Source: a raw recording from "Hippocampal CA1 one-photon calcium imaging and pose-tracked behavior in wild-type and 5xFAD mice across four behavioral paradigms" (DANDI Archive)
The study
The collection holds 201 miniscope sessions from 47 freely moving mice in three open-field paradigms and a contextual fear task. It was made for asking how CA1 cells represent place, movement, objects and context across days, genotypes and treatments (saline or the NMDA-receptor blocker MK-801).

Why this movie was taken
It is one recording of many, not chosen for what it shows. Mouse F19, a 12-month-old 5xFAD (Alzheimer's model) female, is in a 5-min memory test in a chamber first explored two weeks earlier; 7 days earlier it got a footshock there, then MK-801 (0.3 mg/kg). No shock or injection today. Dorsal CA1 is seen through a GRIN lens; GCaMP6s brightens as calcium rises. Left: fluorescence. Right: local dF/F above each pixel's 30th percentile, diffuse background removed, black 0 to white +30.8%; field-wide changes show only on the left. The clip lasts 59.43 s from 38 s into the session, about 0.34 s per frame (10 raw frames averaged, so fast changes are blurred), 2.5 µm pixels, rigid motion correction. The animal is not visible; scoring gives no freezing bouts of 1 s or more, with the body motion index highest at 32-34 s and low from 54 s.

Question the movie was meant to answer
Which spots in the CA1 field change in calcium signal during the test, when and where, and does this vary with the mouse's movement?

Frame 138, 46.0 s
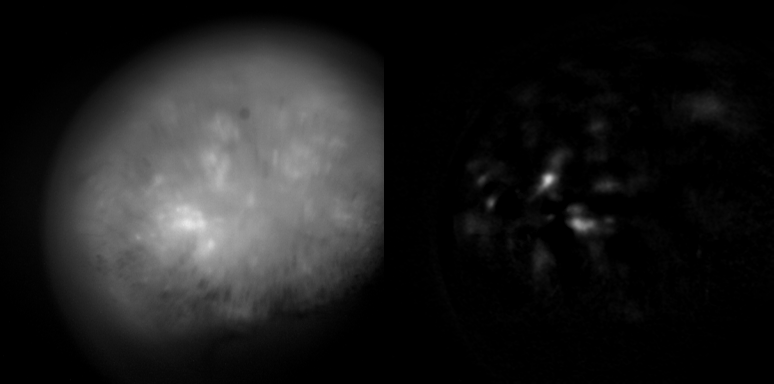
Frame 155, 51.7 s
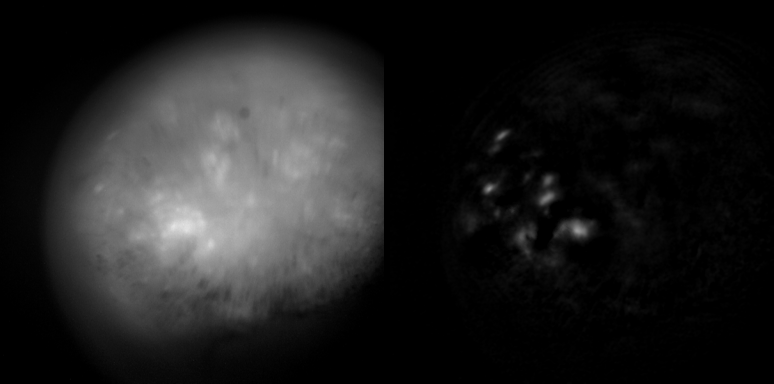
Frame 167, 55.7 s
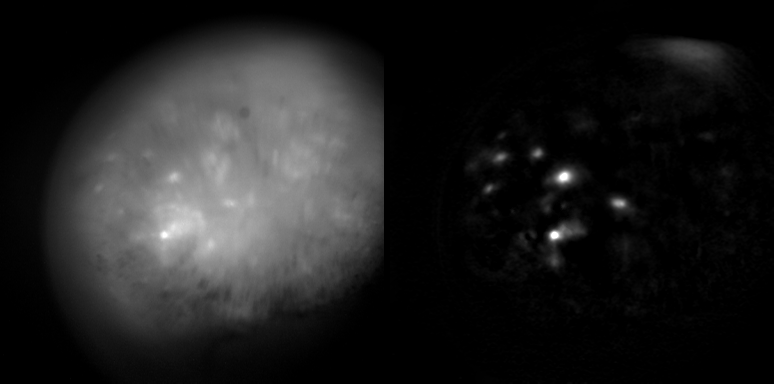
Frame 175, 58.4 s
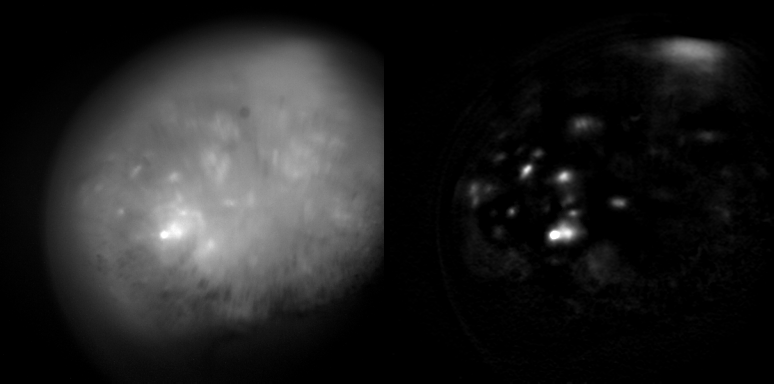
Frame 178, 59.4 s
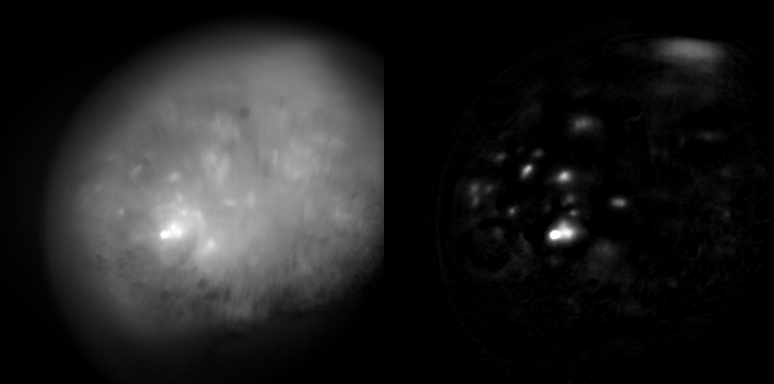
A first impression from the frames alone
The starting constellation returns about 52 s later and is followed by the 12 s constellation, so two states may recur in the same order. Seen: at 51.7-54.1 s three compact sources light at the same places as sources already bright at 0.0 s: the outer early-group cell, the inward cell and the cell farther in. A broad source also lies close to the broad patch of 0 s. The margin soma then fires (55.7 s), followed by the early pair's first-activated member and the compact cell between the early group and the uppermost spots (57-58 s). In the first pass the 0 s set was followed by the pair (about 1 s) and then by the margin soma and the same compact cell (12.1-12.8 s). The notes linked 57-59 s to 12-15 s and saw single cells return, but did not treat the whole set or its order as recurring. Inference: F19 may have re-entered a similar place or state, or an internally generated sequence may have repeated in compressed form. Not all members return and the order is only partly kept: the pair member came before the margin soma the first time and after it the second.

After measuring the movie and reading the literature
Three CA1 cells return; no ordered repeat shown
Three hippocampal cells that were bright at the start of a one-minute clip lit up again about 52-55 seconds later, and slightly more cells than expected were shared between start and end, but the order in which they fired did not repeat, and where the mouse was could not be checked.

The deciding test of a place revisit, tracked position, could not be run, and the test of firing order came out against the claim.

The reader proposed that CA1 in mouse F19 returned at 52 s to its state at 0 s, then passed again to the state seen at 12 s. The single cells are real. On the raw panel, 3 of 3 named compact cells light at the same places, within about 1 px, at 0 s and at 52-56 s. The margin soma and the compact cell of 12-13 s also return at 55-58 s. The broad source does not: its two versions lie 34 µm apart and the later one had been active since 32 s. One member of the early pair stays silent. The outer cell also fires near 9.5 and 21 s.

Did the set return? At 51.7-54.1 s the population resembles 0-1 s no more than shuffled cells do (p=0.20-0.30); a slightly later window is borderline (p=0.05-0.08), and the 12 s set is weak (p=0.08-0.13) or, by onsets, p=0.01. Twenty of 62 sources rise in both the first 15 s and last 9 s, about 17 being expected; the excess is small but fairly consistent over 16 analysis settings (p=0.002-0.10). Partial return of membership is therefore possible. The same measure finds a clearer recurrence, 10-12 s against 22-24 s (r about 0.44).

Did the order return? Not cell by cell: rho=0.02, with no significant value in 16 settings. A coarse score for "0 s set then 12 s set" is nominally high (p=0.02-0.05) while the reverse is not, but the templates were chosen after seeing the movie and removing two cells abolishes it. In the five other movies, one (F11) reaches p=0.05 for the same templates, F08 reaches 0.005 in reverse, and nominal hits are frequent. My shifts break shared rate changes, so these p values are liberal.

Processing limits matter. Averaging to 0.34 s hides fast order, one-photon scatter mixes neighbours, slow GCaMP6s decay prolongs resemblance, and the 59 s excerpt starts after the 0 s cells had fired. None of these makes the three single-cell returns, but they could add to overlap.

I infer reuse of individually tuned cells; tuning is untested. Partial return with a place or behavioural state is the main rival. The motion index differs between passes (254 and 143 against 66-100). The nearest paper opened, PMC6971911, already reports repetitive CA1 population activity during exploration, and PMC8775446 relates CA1 cell firing to field visits. The record does not report this episode. Nothing was tested for genotype or drug; the claim covers one clip of one mouse.

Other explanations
1. Part of an ensemble returns because the mouse revisits a similar place, heading or behavioural state (about 30%). For: the membership excess and nominal ordered score. Against: whole-set match weak; body motion index 254 and 143 at 12-16 s but 66-100 at 54-60 s. Decisive test, tracked position, cannot be run here.
2. Internally generated sequence in compressed form (about 3%). For: about 12 s becomes 3-5 s. Against: order unrelated in 16 of 16 settings; pair member changes place in the order and the other is silent; order within the 0 s set is unknown because it was already lit.
3. Artefact (about 5%). Frame repeats excluded; motion unlikely, as centres repeat within 1 px. Crosstalk in the bright margin, one-photon scatter and slow GCaMP6s decay could create part of the overlap; neighbour-grouped shifts still give p=0.04-0.05. Shifts break shared rate changes, so all p values may be too small.

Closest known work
Nearest opened: PMC6971911 (passages). One-photon CA1 imaging through a GRIN lens in freely moving mice; sliding-window correlation matrices show repetitive population activity while exploring a novel context, reduced in Pcdhβ mutants. Same: population patterns repeating within a session. Differs: no 5xFAD, MK-801 or ordered pair of states.
PMC8775446 (opened, passages): CA1 place cells on a circular track, related to repeated visits to a field. Same: would account for cells returning. Differs: position tracked, no 5xFAD.
PMC12405281 (opened, passages): 5xFAD CA1 one-photon imaging in fear conditioning; network spike and burst measures, no ordered recurrence in the passages read.
PMC13558906 (not opened, abstract start only): 5xFAD CA1 place and context coding, head-fixed.
Left as new: only the particular cells and times in this mouse, and the unproven two-state order.

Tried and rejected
- First global scan: its null was inflated because rolled traces make the clip's ends adjacent; redone with circular distance.
- Ordered score p<0.001 (0 of 1000): whole-clip centring biased the null down; re-centring in the tested epoch gives p=0.02-0.05.
- Planted first-pass traces in the last 15 s: score 1.44 with all cells, 0.75 with half, 0.67 with 30%; observed 0.44 on the same scale.
- 0-1 vs 10-12 s matches as well or better than 51.7-54.1 s (r=0.26-0.33, p=0.01-0.02), partly because of slow decay.
- 0-3.5 vs 21.5-24 s: p=0.03 by activity, 0.64 by onsets; 1-4 vs 22-25 s null.
- Onset matching for 0 s (p=0.11): unsuitable, those onsets precede the clip.
- Cell matching across the two F19 sessions: not done.

